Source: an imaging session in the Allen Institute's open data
# Interneurons that prefer a blank screen: inhibition in the upper visual cortex of a mouse that stopped working

One might expect the inhibitory neurons of visual cortex to work hardest when there is most to see. In this mouse most of them did the opposite. Of 561 interneurons in the top 300 µm of primary visual cortex, three quarters were more active in front of a blank grey screen than during a film. When one picture was dropped from a steady series, 62% began to climb towards that blank-screen state.

None of this required doing a task, because the mouse gave up after about six minutes. The remaining 54 minutes show how the inhibitory network handles pictures that no longer prompt any licking. They also hold an oddity: one picture recruited more than a hundred interneurons, but mostly after a wait of about two seconds.

## The circuit and the experiment

Other work divides cortical interneurons into a few families. Parvalbumin (PV) cells inhibit the cell bodies of excitatory neurons, and somatostatin (SST) cells inhibit their dendrites. VIP cells mainly inhibit SST cells and are inhibited by them in return. SST cells favour strong visual input and VIP cells weak input (Millman et al., 2020, eLife). Two further families, Lamp5 and Sncg, are concentrated near the surface. Gratings excite PV and SST cells, have mixed effects on VIP and Lamp5 cells, and suppress Sncg cells (Bugeon et al., 2022, Nature).

This five-month-old female mouse expressed the calcium indicator jGCaMP8s in inhibitory neurons regardless of family. The recording therefore shows them side by side but cannot name them. Eight planes, from 32 to 294 µm deep, spanned layer 1 and layer 2/3 and were each imaged about 9.5 times a second. Activity is given as percentage fluorescence above baseline (ΔF/F), and differences as points on that scale.

For an hour, a natural image appeared for 250 ms every 750 ms, with grey in between. Each of eight images repeated for at least ten cycles before another replaced it, and licking at the change earned water. There were 351 changes, and 205 flashes were omitted. Five minutes of grey came before and after the task, and five minutes of a repeated film ended the session. In this protocol the images are the mouse's second set, no longer new by this stage.

The mouse caught 10 of the first 33 scored changes and none of the remaining 313. It moved its wheel in short, slow bouts, averaging 1.7 cm/s. Its neurons followed the screen closely, with flash responses beginning within about 50 ms and peaking near 300 ms.

## 1. A missing image activates most interneurons, especially near the surface

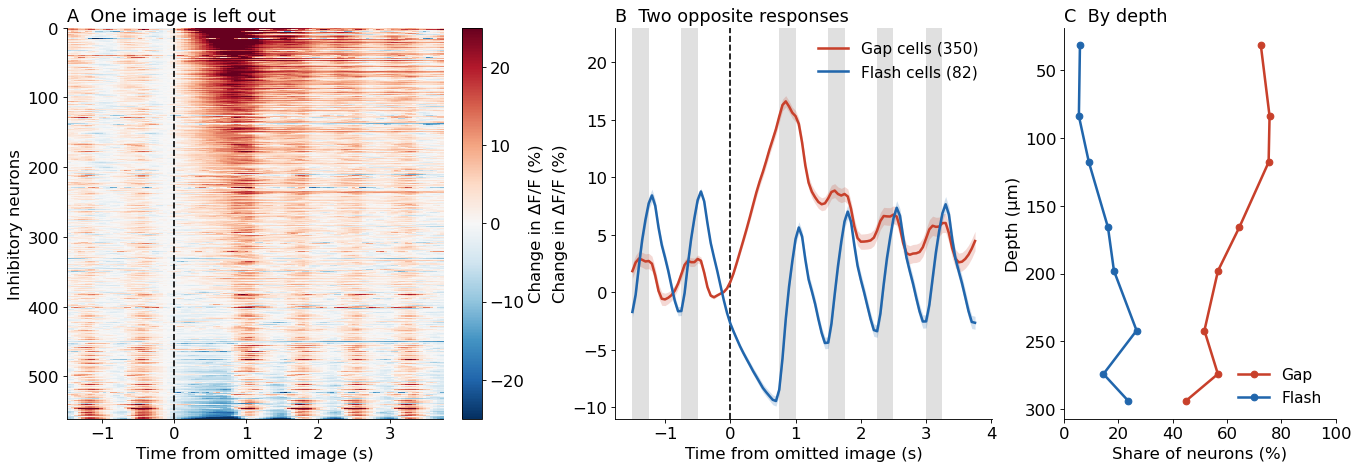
In all figures, grey bars mark images and coloured bands show standard errors.

When a flash was omitted, 350 cells (62%) rose, by an average of 13 points within 0.7 s. I will call them gap cells. Another 82 (15%) fell by 9 points. These flash cells normally responded to each image with a pulse of about 8 points, and without one their calcium simply drained away. The remaining 23% did neither reliably. The names mark two ends of a continuum. Gap cells also showed a small bump at each flash, averaging 1.5 points, but this may be largely glow from surrounding axons and dendrites.

The climb was very dependable. Gap cells as a group rose on 99% of omissions, and the size of each cell's response agreed between alternate omissions (r = 0.96). Ordinary flashes treated as sham omissions picked out essentially no cells. Gap cells rose by 15 points when the mouse was still and 12 when it moved, so movement did not cause the climb. The surrounding glow does not explain it either: 53% of cells still rose when all of that glow was subtracted.

The balance shifted with depth. In the three planes down to 118 µm, 75% of cells were gap cells and 7% flash cells. At 242 µm and below, the figures were 51% and 21%.

VIP cells are known to ramp up during omissions of familiar images (Garrett et al., 2020, eLife). But they are a minority of interneurons, and here even the layer 1 plane consisted of 72% gap cells. Ramping probably extends to other families, with Lamp5 and Sncg cells the obvious candidates. Flash cells behave as SST and PV cells would be expected to. These identities are guesses, and bright, active cells are likely to be over-represented.

## 2. The omission response is the start of a lasting state

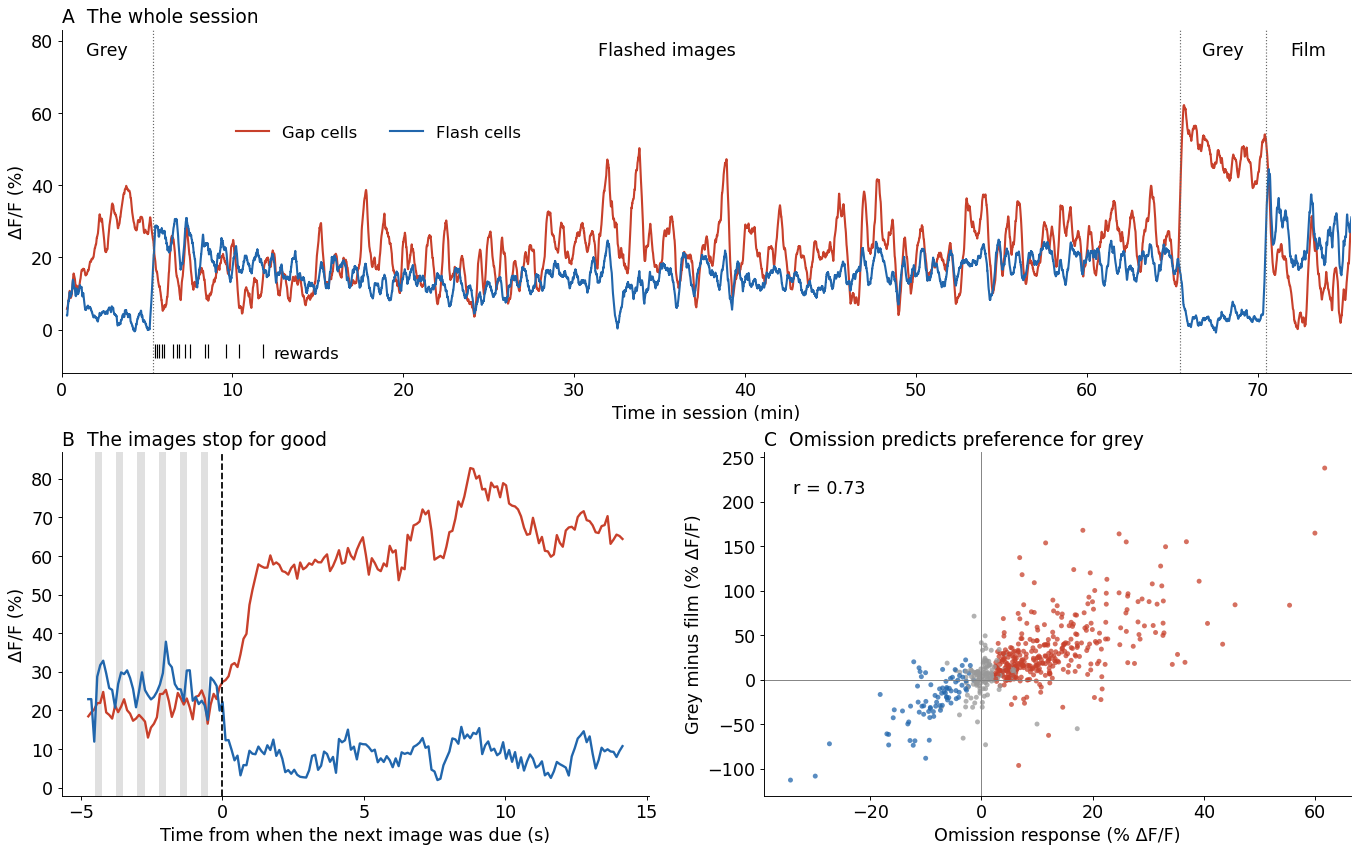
A response to a missing image could signal surprise. Alternatively, it could be what a cell does whenever images stop holding it down. The end of the task helps to separate these, because there the images stopped for good.

Gap cells rose from 21% to 56% ΔF/F within a second and a half of the first missing image. They were still at 46% in the fifth minute, long after any surprise should have passed. Over the whole grey period they averaged 49%, compared with 25% in the last five minutes of flashes and 15% during the film. Flash cells did the reverse, averaging 3% on grey, 19% during flashes and 26% during the film. Across all 561 cells, mean ΔF/F on grey was about twice that during the film, although the mouse moved about equally little in both.

A cell's response to one omitted flash predicted how strongly it preferred minutes of grey to the film (r = 0.73). It also predicted the cell's preference for the opening grey screen over the first minutes of flashes (r = 0.59), which only 52 to 61% of cells showed, depending on the baseline. That grey period came before the day's first image, so the preference is not just a rebound from an hour of stimulation. The slow early rise in panel A comes from the shifting baseline: gap cells were bright from the first minute.

Gap cells began to climb in ordinary intervals too, gaining 1.4 points in the quarter second before a flash, which argues against surprise. The omission response also stayed at about 13 points whether the image had repeated twice or more than ten times, and whether the last omission was seconds ago or long past. That is a weak test, since omissions were always rare.

The likely mechanism is release from suppression. On this view each flash recruits inhibition, or withdraws background excitation, and gap cells recover until the next flash interrupts them. Spike recordings in the same task likewise show cortical firing ramping straight through the time of the missing image (Nitzan and Buzsáki, 2025, Science Advances).

Not everything fits the simplest version. The climb steepened at about the moment the image was due, and with only one flash interval I cannot exclude a learned sense of timing. The climb was also similar after all eight images, although some held the cells much lower than others.

## 3. One picture recruits gap cells after a delay

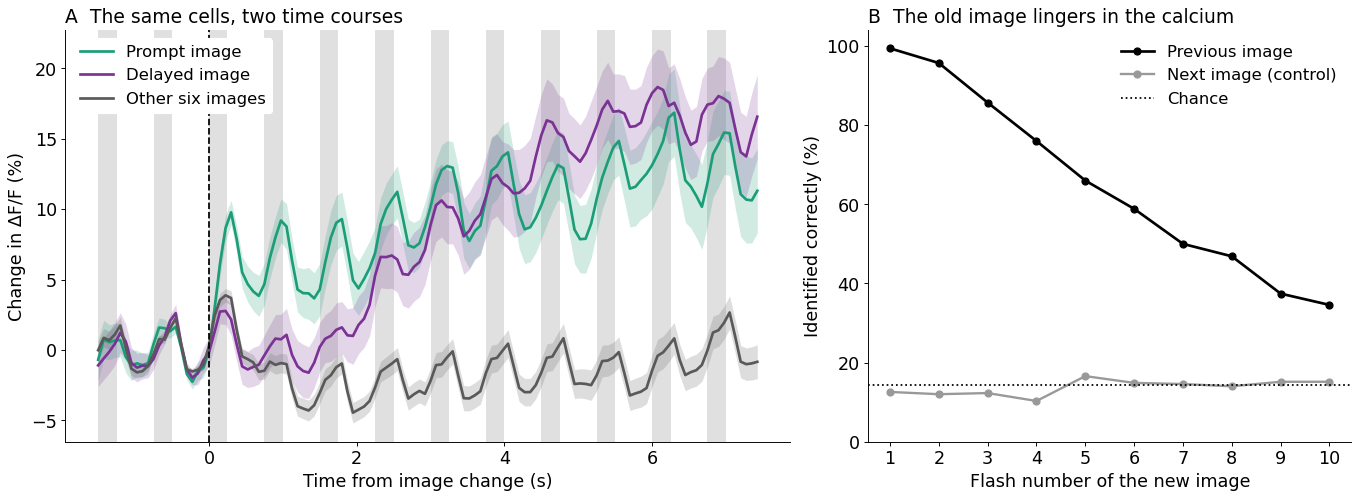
Interneurons were far from indifferent to which picture was showing. The sustained activity of 95% of them depended on the image, and the population identified it on virtually every repeated flash in held-out data. Gap cells largely agreed in their tastes: 69% were most active for one of the same two images, against 24% of flash cells and 25% expected by chance. These two images held gap cells 6 to 7 points above their average, still well below their level on grey. The mouse moved no more than usual while they were showing.

The two favourites worked differently. Between 116 and 156 cells, depending on which half of the trials was used to find them, responded well to both. Four fifths were gap cells. In the other half of the trials, one image raised them promptly, by 5.7 points over the first two flashes and 13 points by flashes eight to ten. The second image produced almost nothing over the first two flashes (0.1 points). Then, about two seconds after the change, the cells took off and reached 17 points. This late growth appeared on 33 of the 36 changes to that image from a non-favourite, in both halves of the hour, and with little or much movement.

Part of the wait is not special to this picture. Changes among the other six images pushed the same cells down by 2 to 3 points over the second and third flashes. Against that dip, the delayed image was already about 3 points ahead by its second flash.

A slow indicator cannot produce the difference between the favourites, because the same cells rose at once for one of them. For the other, firing estimated from the calcium also stayed flat for two cycles and stepped up in the third. The input to these cells probably changes while the stimulus stays the same.

My guess is that a new picture initially drives an inhibitory input that tires after a few repeats, uncovering the gap cells. During sustained stimulation, SST cells are known mostly to weaken over seconds while VIP and PV cells strengthen (Heintz et al., 2022, Nature Communications). About a dozen cells here had the required mirror-image response, falling from 9.5 points to 1.1 as the delayed picture repeated. However, only four qualified in both halves of the trials, and their decline did not predict the late rise from trial to trial (r = −0.14). The source of the delay remains open. The large late rise was noticed after the fact in one picture of eight, and a delayed change in gaze or pupil size could contribute.

## 4. An ignored change still gets one flash of extra activity

The first flash of a new image raised the average interneuron by 6.0 points, against 3.4 for the preceding repeat. A third of cells (34%) were reliably enhanced, or a fifth with all surrounding glow subtracted, and almost none were reduced. Flash cells gained most, responding with 13 points instead of 9. The extra response was gone by the second flash, which gave 1.9 points as gap cells entered their dip, and the third was back at 3.3.

The enhancement survived after the mouse stopped licking (5.6 against 3.2 points) and was present when it sat still. It had been twice as large in the working minutes (9.3 against 4.5), when licks and rewards could add to it. The mouse itself still registered the changes, briefly slowing its wheel by 20 to 30%. So it had stopped answering changes that its visual system continued to detect.

The probable cause is image-specific adaptation: a new picture arrives through rested synapses, which a single flash may be enough to depress. This fast adaptation coexists with the slow build-up described above, so repetition can first weaken the population's response and then strengthen part of it.

## 5. The previous picture lingers in the calcium for seconds

After a change, the population's calcium went on reflecting the old image (panel B above). That image could be identified on 99% of held-out trials at the first new flash and 66% at the fifth. At the tenth, about seven seconds on, the figure was still 35%. Chance was 14%, and the image yet to come could not be identified, which argues against slow drift as the source.

The two groups let go at different speeds. In flash cells the new image's pattern outweighed the old by the second flash. In gap cells that took until the fourth. Omissions left a similar tail, with gap cells still 2.5 points above their earlier level six flashes later.

This is probably not a memory held in spiking. In estimated firing, a noisier measure, identification of the old image fell from 46% at the first flash to near chance by the fifth. The trace also had the same sign as the original response, as leftover calcium would. Much of it is likely to reflect slow calcium clearance and the indicator itself. Gap-cell calcium is best read as a running average over several pictures, which also means that their firing may change more abruptly than these curves suggest.

## 6. Without images, the two groups rise and fall together

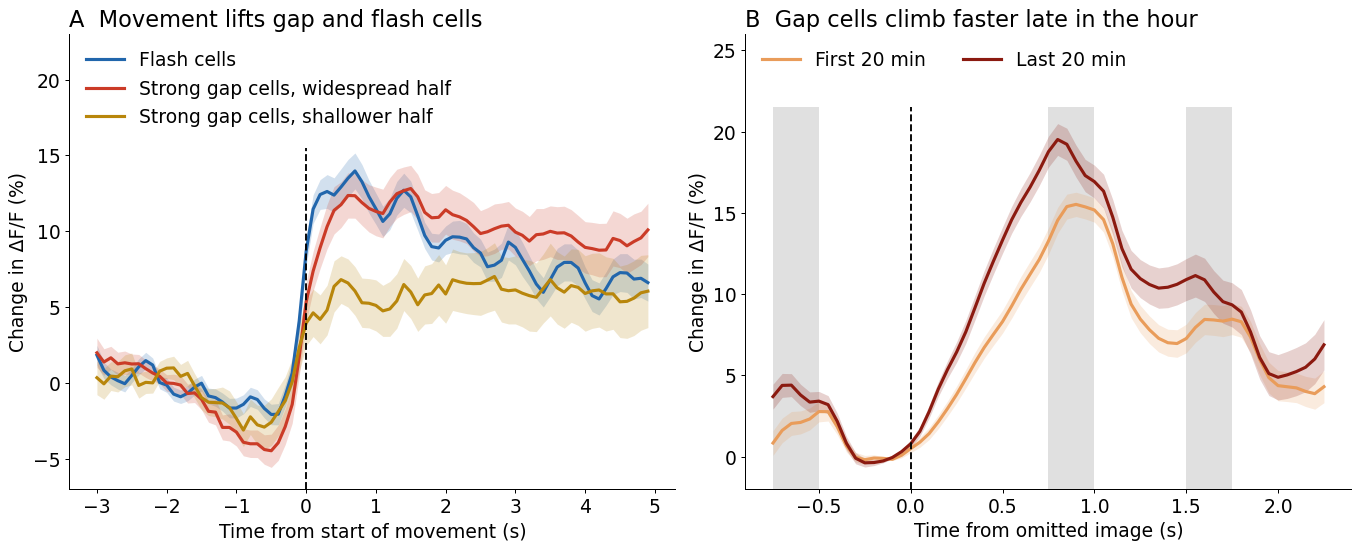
If gap cells and flash cells were simply two sides of a seesaw, they should alternate when left alone. They did not. On the grey screen their average activities were positively correlated (r = 0.31, or 0.25 after allowing for wheel movement). The largest spontaneous fluctuation, about 16% of the variance, carried 84 to 94% of cells in the same direction in the two grey periods.

Movement also lifted both groups. Across about 80 movement onsets during the task, 76% of all cells became more active and 1% less. Gap cells gained 7 points and flash cells 11. This agrees with the finding that locomotion activates VIP, SST and PV cells together during visual stimulation (Pakan et al., 2016, eLife). Shared arousal input is the likely cause. With all background glow subtracted, the correlation was about 0.2 and movement raised 58% of cells. The opposition between the groups thus seems mainly imposed by vision, with any mutual inhibition outweighed at rest by common drive.

Resting activity had finer structure as well. Pairs that fluctuated together before the task also shared their trial-to-trial fluctuations during it (r = 0.51 across well-separated pairs in different planes). They were only slightly more likely to share image preferences (r = 0.16, against at most 0.05 for shuffled cells). Spontaneous partnerships seem to reflect common state inputs more than common visual tuning, although eight images measure tuning only coarsely.

Those partnerships also ordered the 152 strongest gap cells along a gradient with no sharp break, and the order was much the same an hour later (r = 0.79). The two halves of this gradient responded almost equally to omissions, at 22 and 20 points. But one half, 78% of it in the top three planes, gained about 6 points when the mouse began to move. The other, spread more widely in depth, gained 11. The same omission ramp therefore occurs in cells with different ties to behaviour. The movement-sensitive end may be rich in VIP cells and the other in another family, but only molecular labelling could tell.

## 7. Over the hour, gaps gain on images

The omission response did not habituate. It grew by half, from 10.9 points in the first 20 minutes to 16.3 in the last 20 (panel B above). It increased in 81% of gap cells and in all eight planes. Meanwhile the average interneuron's response to a repeated flash shrank from 3.7 to 2.4 points, and that of flash cells from 9.0 to 7.7.

The growth remained when the mouse was still (11.7 to 17.6 points). It did not arrive when the mouse quit: the response was 11.5 points during the brief working period and 10.6 over the following 14 minutes. The focal planes drifted by 5 to 10 µm, which may affect the size. Against a fixed baseline, the response doubled in cells that brightened over the hour and did not grow on average in those that dimmed. But it still grew by a third in cells whose brightness held steady, and a simple change in optical gain would not enlarge one response while shrinking the other.

A plausible reading is that thousands of flashes gradually weaken the visually driven suppression, so gap cells escape from it sooner. This would be a within-session counterpart of the known shift of VIP cells from responding to novel images to ramping between familiar ones (Garrett et al., 2020). A slow decline in alertness could do the same, and pupil size was not available to test it.

## What this suggests about the circuit

In this one mouse, visual input changed which interneurons were active. A minority, more common at depth, followed each picture. A majority, most dominant near the surface, was most active with nothing to see, was held down to different degrees by different pictures, and began to recover within each half-second gap. Movement raised both.

If many gap cells inhibit other interneurons, their high resting activity could keep the cortex sensitive to faint input, as has been proposed for VIP cells (Millman et al., 2020). If many inhibit the dendrites of excitatory neurons in layer 1, a picture would instead lift a standing brake on those dendrites. Excitatory cells were not recorded, so both remain hypotheses. What the session does show is that a large, reliable response to a missing image needs no task engagement, and that it comes largely from cells that prefer a blank screen anyway.

